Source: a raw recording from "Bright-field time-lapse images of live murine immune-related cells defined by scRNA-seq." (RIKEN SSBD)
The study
The depositors filmed single live mouse cells, then isolated each with an automated cell picker and assigned its type by single-cell RNA sequencing. One set covers three cell lines (T cell, leukemia, hematopoietic progenitor); the other covers primary blood CD4+ T, CD8+ T and B cells.

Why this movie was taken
It is one of many recordings in a collection pairing label-free images with sequencing-defined cell types, and was not chosen for any event. It shows one cell of the hematopoietic progenitor line, apparently imaged in a mixture of the three lines (inferred from the file name). Greyscale bright field, Nikon Ti2-E, 20x objective, one focal plane; brightness is optical contrast and depends on focus, not a reporter. 30 frames, 1 min apart, 0 to 29 min. The field is a 32 x 32 µm crop, enlarged 4x to 0.08 µm per pixel, with fixed contrast and no frames dropped or averaged. The crop appears re-centred on the cell in each frame (inferred), so travel across the dish cannot be read. No treatment or control is recorded; medium, temperature and substrate are unknown.

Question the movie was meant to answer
What do the outline, size and internal texture of this cell look like in bright field, and do they change over 29 min?

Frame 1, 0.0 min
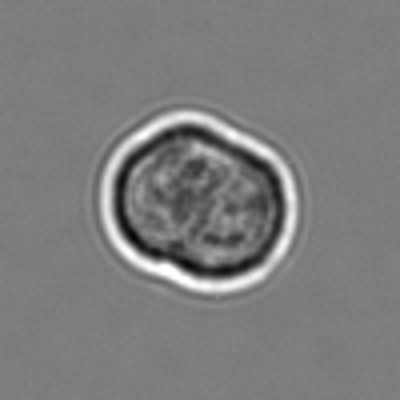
This is a single cell of a mouse hematopoietic progenitor line, a blood-forming type that normally grows suspended or only loosely attached. Such cells usually have a large nucleus in a thin shell of cytoplasm packed with mitochondria and vesicles. Beneath the membrane, an actin-myosin cortex sets the shape: its tension rounds the cell, and local contraction or weakening dents or bulges it. The recording asks how stable outline, size and texture are over half an hour in an unperturbed cell. Without a label, contrast comes from refractive index and focus, so no organelle can be identified by brightness alone.

The cell now looks intact and compact but clearly elongated, about 14 µm long and only 11 to 12 µm across its waist, with a continuous, sharp margin and no blebs or spread lamella, so it is probably weakly adherent. Its cortex is not evenly rounded: a small notch on one flank faces a flattened, slightly concave stretch on the other, giving two faint lobes. Uneven cortical contraction, as in a cell changing shape, could produce this; an early division furrow is possible, but one frame cannot separate them. The interior is coarsely mottled, with dense patches in both lobes and no clear nuclear boundary, so nuclear state and cell-cycle stage remain open.

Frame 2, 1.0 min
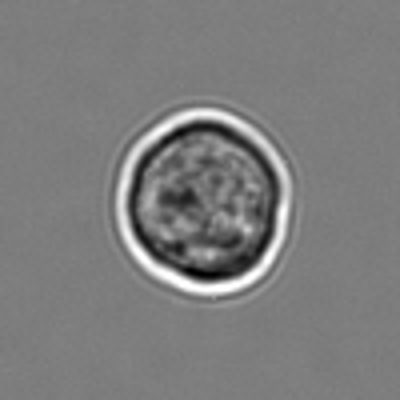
The cell has relaxed its two-lobed shape within a minute, pulling in along its long axis by about 1.5 µm and extending slightly across it, so it is now nearly round. The sharp flank notch has opened into a shallow slope and the flattened stretch opposite bulges outward, while a slight new dent appears on another flank. This weakens the division-furrow reading, since a furrow normally deepens over minutes. More likely the actin-myosin cortex is redistributing its tension, with local contractions easing in one place and arising in another.

A dense bar in one lobe and a patch beside the old notch seem to keep roughly their places, which favours true deformation over simple rolling, although some tilt remains possible. Elsewhere the mottling is rearranged, with a denser patch off-centre, probably from organelles moving as the cytoplasm deforms, or from a focus shift. The slightly smaller outline need not mean lost volume, because a rounding cell can also grow taller.

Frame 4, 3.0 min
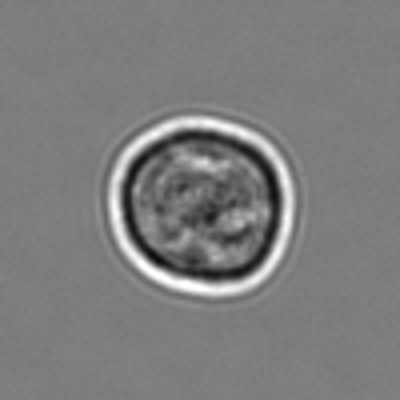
The cell's cortex keeps remodelling without committing to one shape. The shallow dent on one flank was still there at 2 min and was gone a minute later, leaving that side smoothly convex. Over the interval the cell shortened by roughly half a micrometre along its former long axis and widened by a similar amount across it, so its slight elongation changed direction while overall size hardly changed. Dents that fill within a minute or two fit transient, local actin-myosin contraction better than a division furrow, which would normally persist and deepen.

The interior is not simply reshuffled: between 2 and 3 min the mottling turns in the plane by about 15°, and a short dense bar near one edge stays recognisable within it. The whole weakly attached cell probably swivelled a little, although streaming of the contents inside the cortex could look the same. The turn is too small to carry the old dent out of sight or to account for the new long axis, so real reshaping occurred too. In the minute before, the pattern changed more, and the off-centre dense patch dispersed or left focus. Faint inner arcs may be edge fringes, so they do not establish a nuclear boundary.

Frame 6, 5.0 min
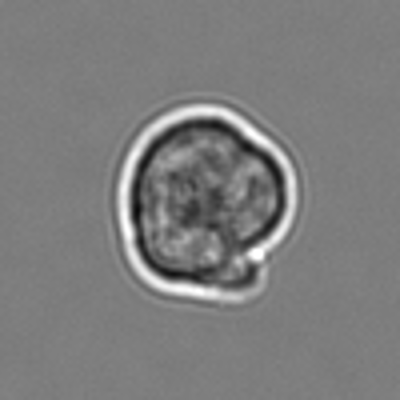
The cell has now broken from mild denting into strong local deformation, pushing out a blunt lobe about 2 to 3 µm across, set off from the body by a deep, one-sided cleft. The lobe reaches about 1 µm beyond the rest of the margin and the cleft cuts in by a similar amount, so protrusion and infolding both contribute. At 4 min that margin was still smoothly convex, so the lobe formed in about a minute. This is fast enough for a bleb, in which cortical pressure drives membrane and cytoplasm out through a weak spot. Its hooked shape and mottled contents also suit an actin-driven pseudopod, and brightness cannot separate the two.

The contents have meanwhile turned in the plane by about 20° in each of the last two minutes, so the cell probably swivels on a loose contact while it deforms. A flank that flattened at 4 min now carries a shallow dent, but because of the turn it may not be the same patch of cortex. The cell lengthened by roughly 1.3 µm toward the lobe's side. Such a small, off-centre lobe argues against cytokinesis, which usually pinches near the middle. The intense spot in the cleft could be light focused by the sharp fold, so it need not be an organelle.

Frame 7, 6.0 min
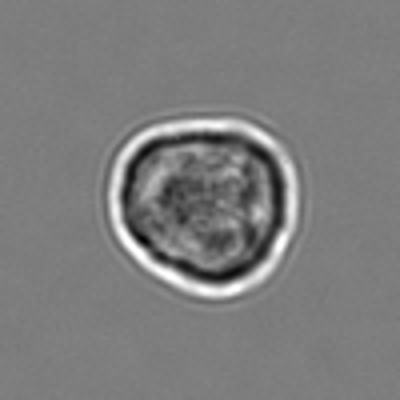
The cell has taken back its lobe within a minute and restored a continuous, compact outline. The deep cleft is gone, leaving at most a faint slope on that flank, and the dent on the other side has filled. The cell shortened by about 1.5 µm along the axis that had lengthened and widened by nearly 1 µm across it, so it probably redistributed its contents with little volume loss. Blebs in other cells often retract over a minute or so as actin and myosin rebuild beneath the membrane, so this timing fits, but a collapsing pseudopod or a lobe turned out of view would look similar.

The cortex is still uneven, with two flattened stretches giving a blunt, angular shape. The intense spot vanished with the cleft, supporting an optical origin in the fold. The central dense region is now broader and off-centre, with new patches near the former cleft, suggesting that organelles shifted as the cell re-formed, or that it tilted. The reversal further weakens cytokinesis.

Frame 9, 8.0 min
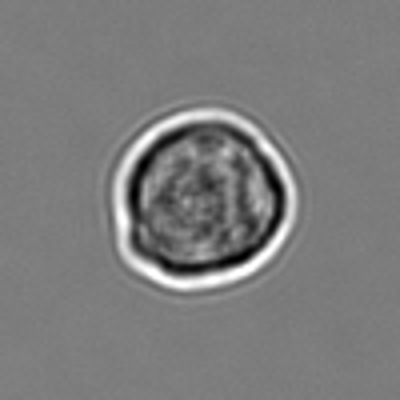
The cell keeps shifting its cortical tension from place to place, now through small deformations rather than another large lobe. One flank that was flattened at 6 min filled to a smooth curve by 7 min, then gained a low swelling about 4 µm wide between two slight notches by 8 min. Cortical relaxation followed by weak local bulging could explain this sequence, as could a small actin-driven protrusion; one frame cannot show whether it will grow. The other flattened side first became peaked, then rounded, while a faint dent appeared beside it. Overall size barely changed, so the cell is probably redistributing its contents rather than swelling or shrinking.

The interior is somewhat steadier than the margin: a dense strip about 5 µm long, parallel to one flank, and a near-central patch both stay recognisable from 7 to 8 min. That favours local deformation over extensive rolling in that minute. The strip could be aligned organelles or a nuclear edge, but without a label neither is established.

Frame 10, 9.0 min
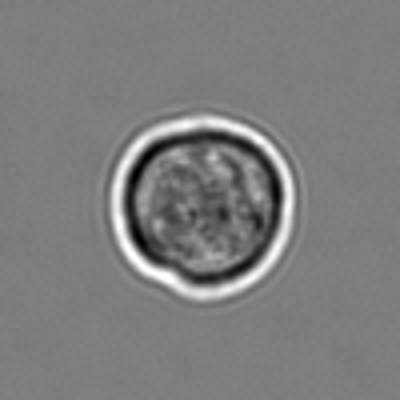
The cell absorbs its low swelling rather than building it into another lobe: one bordering notch has smoothed away, while the other persists as a single step in an otherwise nearly round margin. The flattened flank beyond that step has filled outward, and the faint dent on the opposite side is gone. Overall diameter hardly changes, so the cortex has probably evened out its tension and shifted contents locally, leaving one spot contracted or folded. A small bleb or protrusion being withdrawn would look much the same.

The dense strip is still recognisable but more oblique and less continuous. It and a neighbouring light patch have shifted in the same direction around the centre, as has the surviving notch, which suggests a modest turn of the cell. Turning alone would not erase the other notch, so real reshaping also occurred. Sharper dense spots near the centre and at the strip's end could be organelles gathering or entering focus.

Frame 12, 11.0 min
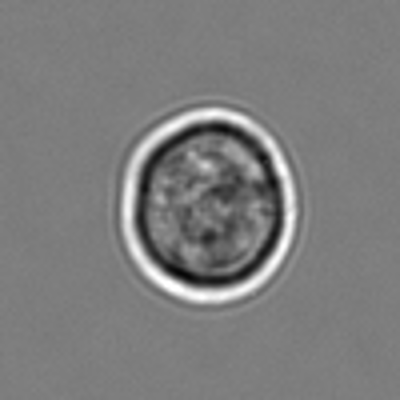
The cell completes its recovery and then swivels as a whole. The last notch is gone by 10 min, leaving a nearly round outline with one faintly uneven flank, so whatever held that fold had released within a minute. Between 10 and 11 min the mottling turns in the plane by about 40°, and the outline turns with it, as expected for a rounded, loosely attached cell pivoting on its contact. Most of the apparent new elongation is therefore the old long axis swinging round. True lengthening is only about 0.3 µm, with about 0.4 µm of narrowing, giving a blunt oval with flattened shoulders around one end. Mild squeezing by the cortex along the flanks could displace cytoplasm toward the ends in this way. The smooth, notch-free ends give no sign of a new bleb or a division furrow.

The contents had rearranged more in the minute before: the dense strip loses its identity by 10 min as a broad dense patch, about 3 µm across, appears off-centre, through organelle movement, tilt or focus. A minute later that patch has been carried round with the cell and is smaller and less compact. The strip's loss makes a stable nuclear edge less likely.

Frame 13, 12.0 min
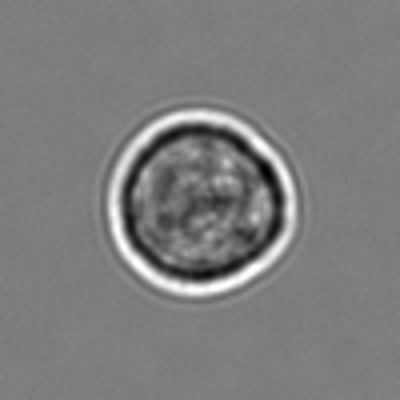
The cell swivels back within a minute and rounds up, pushing out a broad, low bulge on one flank. Its mottling turns by about 50° in the direction opposite to the turn just before, roughly restoring its earlier orientation, so the contents are largely carried along rather than reshuffled. A weakly attached cell rocking on its contact could do this, though a cause is not visible. The outline does not simply turn with them: the cell becomes about 0.6 µm broader at its narrowest and hardly shorter, so its dimensions are almost equal and large volume loss is unlikely.

A shallow dent borders the bulge on one side and a flattened stretch on the other. Cortical contraction beside a more relaxed region could displace cytoplasm this way. The bulge is much wider and shallower than the 5 min lobe and has no deep cleft, so it looks more like regional deformation than a discrete bleb, although an early pseudopod or tilt remains possible. With the oval shape so quickly lost, it was probably not the start of division. A near-central dense patch persists but is now more bar-like, and new patches lie nearer two flanks, so some local rearrangement or focus change accompanies the turn.

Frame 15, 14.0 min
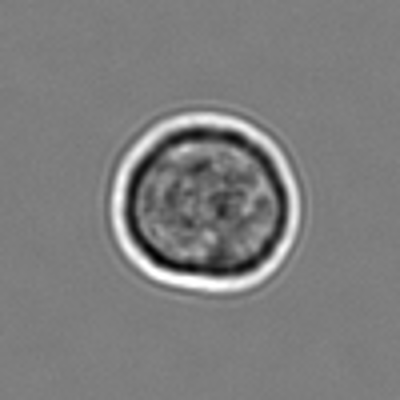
The cell absorbs its broad bulge over two minutes rather than developing it into a protrusion. At 13 min the dent beside the bulge was shallower, little more than a straight stretch, and it is now almost smoothed into the flank. The flattened side at the bulge's other border has rounded out, while the neighbouring stretch of margin flattened at 13 min and is now very slightly concave. The cortex has probably relaxed around the old bulge as contraction shifted to the adjacent side. The cell is about 0.7 µm shorter across the newly flattened side, with little change in width, so volume loss need not be involved.

The mottling held its orientation until 13 min, then turned in the plane by about 40° in one minute, while the outline kept nearly the same shape and orientation. The contents therefore moved relative to the flattened stretches. Either the interior slid round beneath the cortex, or the whole cell swivelled and its cortex flattened anew in the same direction, for example against a nearby contact; the movie cannot tell these apart. The pattern is only partly preserved through the turn: the near-central dense bar spread and then became more compact again, and a short dense bar now lies opposite the flattened side, so some local movement or focus change is likely too.

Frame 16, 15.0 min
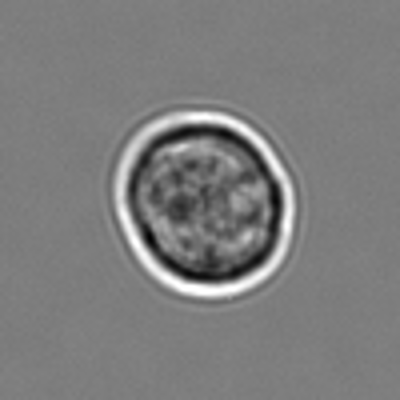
The cell relaxes the flank that had just drawn in and tightens two others, so its contraction is again short-lived and mobile. The slightly concave stretch has filled to a smooth curve within a minute, while two roughly opposite flanks have straightened, one ending in a shallow shoulder. The cell is now a blunt oblique oval, about 0.5 µm longer across the formerly concave side and narrower by a similar amount at right angles. Cortical squeezing along the straightened flanks probably displaced cytoplasm between them, without requiring a volume change. Neither flank forms a furrow.

The compact near-central dense patch has dispersed or left focus, and a broader one, about 2 µm across, now lies off-centre on the other side. A dense area beside the refilled margin and a spot near the opposite edge roughly keep their places, which argues against simple in-plane turning. Organelles probably shifted as the cell deformed, though tilt or focus change could contribute.

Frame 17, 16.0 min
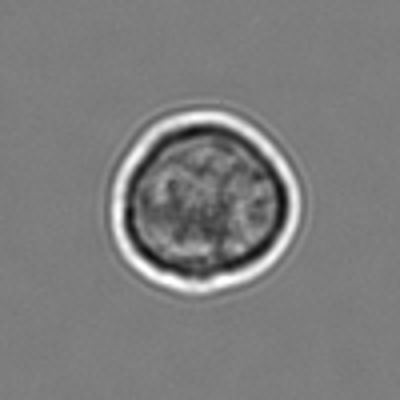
The cell has started another small local protrusion while its contraction moves on again. A low swelling about 4 µm wide, between two slight notches, has appeared within a minute on an end that was smoothly convex. It resembles the 8 min swelling, so a weak spot in the cortex may be yielding to internal pressure as an incipient bleb, though a small actin-driven protrusion is equally possible. Its fainter margin suggests a thin edge, but focus could do the same.

Of the two straightened flanks, one has rounded out while the other stays straight, its shoulder smoothed into a blunt corner. A third flank has newly flattened, giving a rounded triangle. The cell is about 0.7 µm wider and slightly shorter, so contents were probably redistributed rather than gained.

The compact off-centre patch has given way to a broader, more diffuse dense region across the middle, and a thin dense strip lies just inside the swelling. Organelles probably shifted with the cytoplasm, although tilt or focus could contribute.

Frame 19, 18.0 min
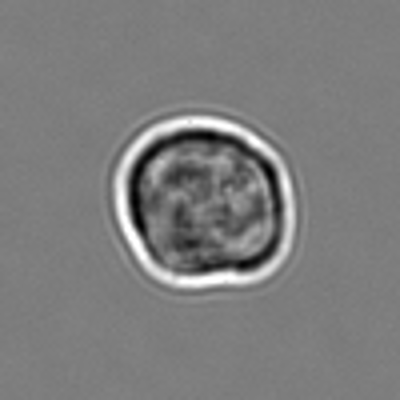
The cell does not develop its low swelling into a discrete lobe; it absorbs it into a broader, angular outline. By 17 min the swelling had widened and one bordering notch had eased, while a separate dent formed on the flattened flank. By 18 min that dent is shallower and the swelling's other border persists as a broad, shallow concavity. The margin beside it has pushed out into a rounded corner, and the flank on the opposite side of the old swelling has straightened. Cortical contraction probably drew in some stretches and displaced cytoplasm into the new corner, though turning or tilt could contribute. The cell is roughly 0.7 µm smaller along both main axes, but the new corner and unseen height mean this need not be volume loss. The one-sided concavity does not resemble a division furrow.

The diffuse central density split into two patches by 17 min, then gave way to a different pattern with a dense bar off-centre. A compact dense spot inside the swelling was also transient, so organelle movement and focus cannot be separated.

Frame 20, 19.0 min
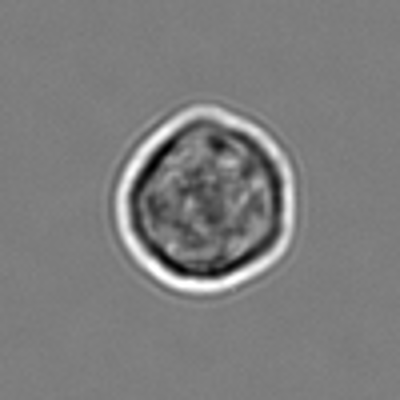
The cell has pushed out a blunt peak on the side roughly opposite its old concavity, while that concavity has filled to a convex curve within a minute. The recent rounded corner has partly drawn in, leaving a straight oblique flank, and the stretches beside the peak have also straightened. Cortical tightening along these flanks probably drove cytoplasm toward the peak, although local actin assembly could push it out directly. The peak's fainter margin suggests a thinner edge, but focus or tilt could do the same. No deep cleft sets it off as a discrete bleb, and no furrow has formed.

The cell is about 1.2 µm longer along the axis of the peak with almost unchanged width, so the smaller outline at 18 min was probably a passing change of shape or orientation, not lasting volume loss.

The dense bar has given way to finer, scattered mottling, and a compact dense spot lies just inside the peak. It could be an organelle carried there or one newly in focus.

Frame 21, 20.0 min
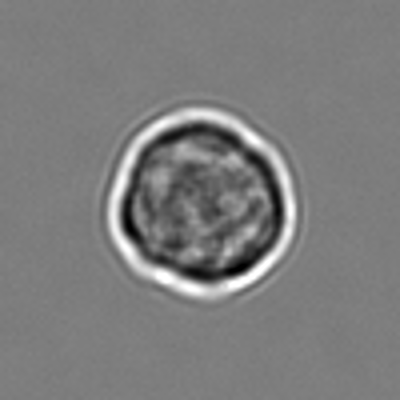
The cell has drawn its blunt peak back into a broad, rounded cap within a minute, and contraction now shows at two new places. The straight flanks on one side of the peak and diagonally across from it have filled outward, while shallow dents have formed on the other two. The cell is about 0.7 µm wider with its length almost unchanged, so cytoplasm probably moved from the peak into the relaxing flanks. The old peak's margin is now as strong as its neighbours', consistent with a thin protrusion being withdrawn, although tilt could also restore it.

The two dents lie nearly opposite each other, so an early furrow deserves a second look. They are shallow, however, and similar dents have been transient, which makes separate cortical contractions more likely.

The compact spot inside the peak has gone, so it either moved or left focus. A dense area near the centre stays recognisable, while an oblique dense band and a patch near one dent stand out more clearly, suggesting partial rather than complete rearrangement.

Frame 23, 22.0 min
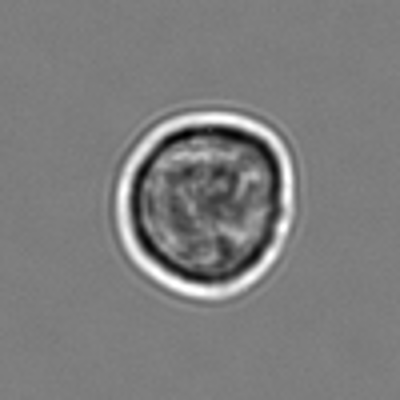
The cell releases both opposing dents within a minute, which rules against the furrow considered at 20 min, since a division furrow would normally persist and deepen. By 21 min one dent has filled to a convex curve and the other is almost straight. The end opposite the old peak narrows to a small point beside a straightened flank, then broadens into a smooth cap by 22 min. Contraction has now reappeared on a different side, where the margin is flattened and ends in a small, sharp notch without a partner opposite. A local actin-myosin pull could fold the surface this way, though the edge of a small withdrawn or emerging bulge would look similar. The cell is about 0.9 µm narrower with little change in length, which may reflect lost side bulges or greater height.

The contents hold together rather than reshuffle. From 21 to 22 min a light band beneath one margin and a dense patch near the once-pointed end persist, and the mottling as a whole turns in the plane by about 12°, so the cell probably swivelled slightly. Central patches merge into a curved density, so there is some local movement or focus change, but wholesale rolling in that minute is unlikely.

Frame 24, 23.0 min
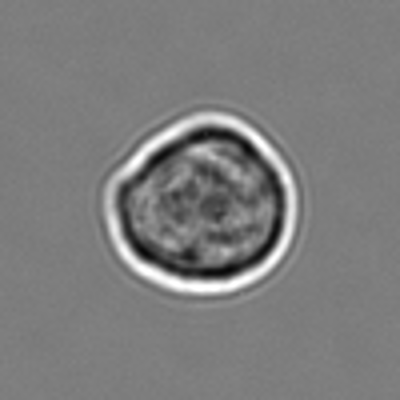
The cell swivels by about 40° within a minute and reshapes its margin as it does so. A light band beneath the margin, a peripheral dense patch and the mottling as a whole turn together, and the long axis swings by nearly the same angle. Most of the apparent widening is therefore the cell pointing a new way: its longest dimension grows by only about 0.4 µm and its shortest hardly changes, so neither this nor the narrowing at 22 min need mean a change in volume. Loose attachment would let the cell turn like this.

The sharp notch has been released, leaving that flank smoothly convex, and a blunt shoulder stands out elsewhere, with the margin next to it straightened and meeting it at a small step. The turn is far too small to carry the old notch to the new step, so the shoulder is a new deformation. Another flank has also straightened, leaving a blunt corner between the two. Cortical tightening along these flanks probably drove cytoplasm into the shoulder, whose fainter margin suggests a thin edge. It could be an incipient bleb or an actin-driven protrusion, though focus or tilt could also weaken the margin. The curved central density has broken up, leaving a rounded patch about 2 µm across; it could be clustered organelles or a nuclear structure, but neither is established.

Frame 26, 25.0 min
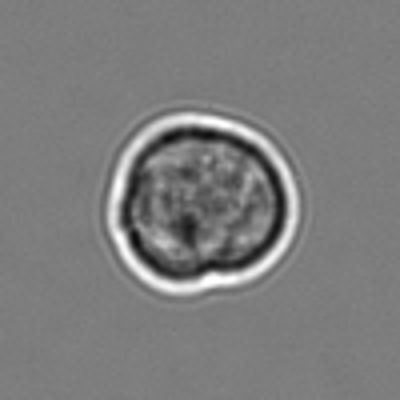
The cell absorbs its blunt shoulder by 24 min, becoming about 1 µm narrower and a blunt oblique oval, then deforms again within the next minute. By 25 min two new notches, one clear and one small, bound a broad, low bulge almost 8 µm across, and the cell has regained most of its lost width. Local cortical pinching at the notches probably lets the stretch between them bow out. The bulge could be an early bleb or a pseudopod. The notches bound one side rather than face each other, so they look more like the edges of a bulge than a division furrow.

A dense spot near the margin and the mottling around it keep their places until 24 min, so the shoulder was lost without the cell turning. By 25 min the pattern has probably turned back by about 35°, against the direction of the 23 min turn, although the match is weaker because the contents also changed. A larger dense wedge now lies about 2 µm deeper than the old spot, inside the clearer notch. This could be the same material drawn inward against the turn, or a separate structure entering focus. The rounded central patch dispersed or left focus by 24 min, which weakens a stable nuclear structure.

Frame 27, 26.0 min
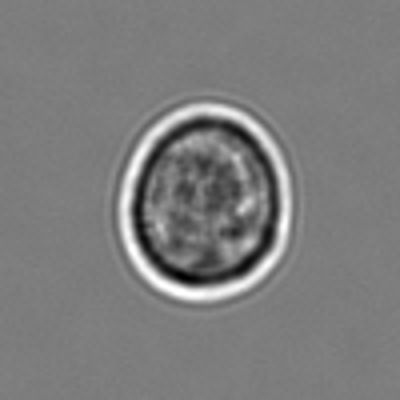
The cell releases both notches within a minute and absorbs the broad bulge between them, becoming a smooth oval. It narrows by about 1.5 µm and lengthens by about 1.3 µm at right angles, one of the larger one-minute shape changes so far. Cortical tightening along the flanks, with relaxation at the pinched sites, probably pushed cytoplasm toward the ends without requiring volume loss. Only a short straightened stretch beside a blunt corner remains uneven, so the 25 min notches look like another transient contraction and the bulge did not mature into a bleb or pseudopod.

The mottling turns in the plane by only about 20°, while the long axis swings by about 70° the other way. Swivelling therefore cannot explain the new long axis, which must come from real deformation, although tilt may add to it. The dense wedge is gone, while a compact dense patch now lies near the blunt corner and broader mottling fills the middle. Some organelles probably moved with the deforming cytoplasm, or different ones came into focus, within a pattern that otherwise turned as a piece.

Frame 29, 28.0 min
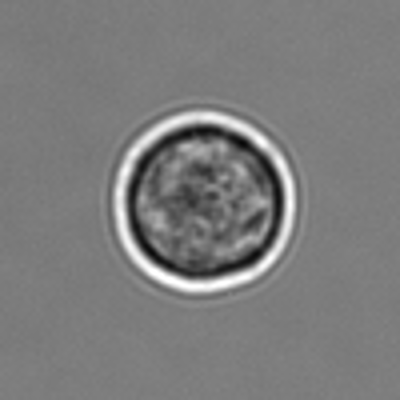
The cell undoes its elongation in two steps, becoming nearly round by 28 min. It first widens by about 0.8 µm, then most of its shortening follows, for a total of about 1.3 µm. At 27 min one flank was drawn into a shallow dent and the flank diagonally opposite had straightened. A minute later the dent has filled, so this pair was not a division furrow. The cortex has probably relaxed there and let cytoplasm return to the sides, with little need for volume loss. Weak contraction remains as a faint flattening on the straightened flank and a slightly concave stretch beside the old blunt corner.

The compact dense patch near that corner appears to stretch into an oblique band about 4 µm long by 27 min, then shortens to about 2.5 µm and lies closer to the margin. It could be organelles aligned by the deforming cytoplasm or a fold, and tilt could change its length. Its place, and a persistent light patch near the opposite flank, argue against simple in-plane turning. The central mottling becomes finer and still shows no nuclear boundary.

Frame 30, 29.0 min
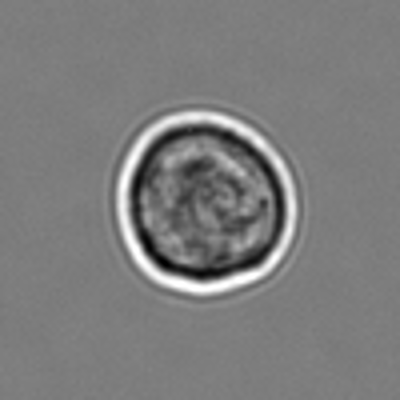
The cell ends the recording still remodelling its cortex, this time by tightening a side already faintly flattened. The stretch that was barely concave at 28 min has drawn in further, and the flank next to it has straightened, leaving a blunt point between them. Local actin-myosin contraction that outlasts one minute could explain this, although tilt remains possible. Length and width change by less than about 0.3 µm, so the cell has probably only redistributed its contents. The drawn-in stretches flank a point and form no equatorial furrow.

Most of the mottling is carried round in the plane by about 15° without losing its pattern, so the cell probably swivels slightly once more. Within it, the oblique dense band has given way to a curved density lying deeper and a small dense spot near the margin. Curved densities now partly surround a lighter centre, but a nuclear outline is not established.

Over 29 min, the cell stayed intact and compact, reversing nearly every deformation within minutes and turning back and forth in place, without dividing or spreading. Its outline is therefore unstable at one-minute sampling, its texture partly changes and partly just turns, and its overall size shows no sustained trend.

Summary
This hematopoietic progenitor stays compact and apparently weakly adherent, while its cortex, the contractile actin-myosin layer known from other cells to set shape, probably keeps shifting tension from place to place. Tightened stretches would dent or straighten, and cytoplasm would move into relaxed neighbours. The cell began two-lobed, with a flank notch (0 min), and was nearly round by 1 min. Its strongest deformation was a blunt lobe 2 to 3 µm across, set off by a deep cleft at 5 min and gone by 6 min. Low swellings followed at 8 and 16 min, a broad bulge at 12 min, a blunt peak at 19 min, a sharp notch at 22 min and a notch-bounded bulge at 25 min. Each was absorbed or reshaped within one to three minutes. The cell elongated along a new axis at 26 min, was nearly round by 28 min, and ended with a blunt point. Meanwhile its contents turned back and forth in the plane: about 55° from 2 to 5 min, 40° one way and 50° back between 10 and 12 min, and about 40° at 13 to 14 and 22 to 23 min. It neither divided nor spread.

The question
The movie answers the question clearly for outline, and partly for size and texture. The outline is continuous and compact but irregular, changing at one-minute sampling: two-lobed at 0 min, lobed at 5 min, notched around a swelling at 8 min, a blunt oval at 15 min, notched on one side at 22 min and bluntly pointed at 29 min. The cell is 12.7 to 14.2 µm at its longest and 11.3 to 12.5 µm at its narrowest, and its outlined area stays near 124 µm², within about 5%, without a sustained trend. Some apparent changes in width and length, as at 11 and 23 min, are mostly the cell turning. One focal plane cannot give volume. The interior is coarsely mottled throughout. In most minutes its pattern is recognisable once this turning is allowed for; in a few (1 to 2, 9 to 10 and 17 to 19 min) it changes more, through movement, tilt or focus. No nucleus can be delineated.

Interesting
1. Deformations arise on different flanks and usually reverse within one to three minutes. This could be excitable actin-myosin activity, or a cell trying to polarise without lasting traction. The reversals are clear, but the mechanism is a guess. Filming labelled actin and myosin every few seconds, with and without a myosin or ROCK inhibitor, on adhesive and non-adhesive surfaces, would test this.

2. The 5 min lobe appeared and vanished within about a minute each way. It could be a bleb or an actin-driven pseudopod; confidence in the event is high, in its type low. Its size and speed resemble blebs of Arp3-depleted T cells, about 3 µm across, growing in 19 s and retracting in 32 s (PMC7028084). A membrane marker with an actin label would decide, since a growing bleb initially lacks filamentous actin (PMC3989058). Arp2/3 inhibition alone would be a poor test, because losing Arp2/3 can itself cause blebbing (PMC7028084).

3. The contents repeatedly turn in the plane by up to about 50° a minute and can reverse. At 10 to 11 min the outline appears to turn with them, as if the whole cell swivelled on a loose contact; at 13 to 14 min it does not, so either the interior slipped beneath the cortex or the cortex flattened anew in place. Confidence in the larger turns is high, in their cause low. Marking the cell surface with beads while imaging the nucleus and mitochondria in three dimensions would separate whole-cell turning from internal flow and measure volume.

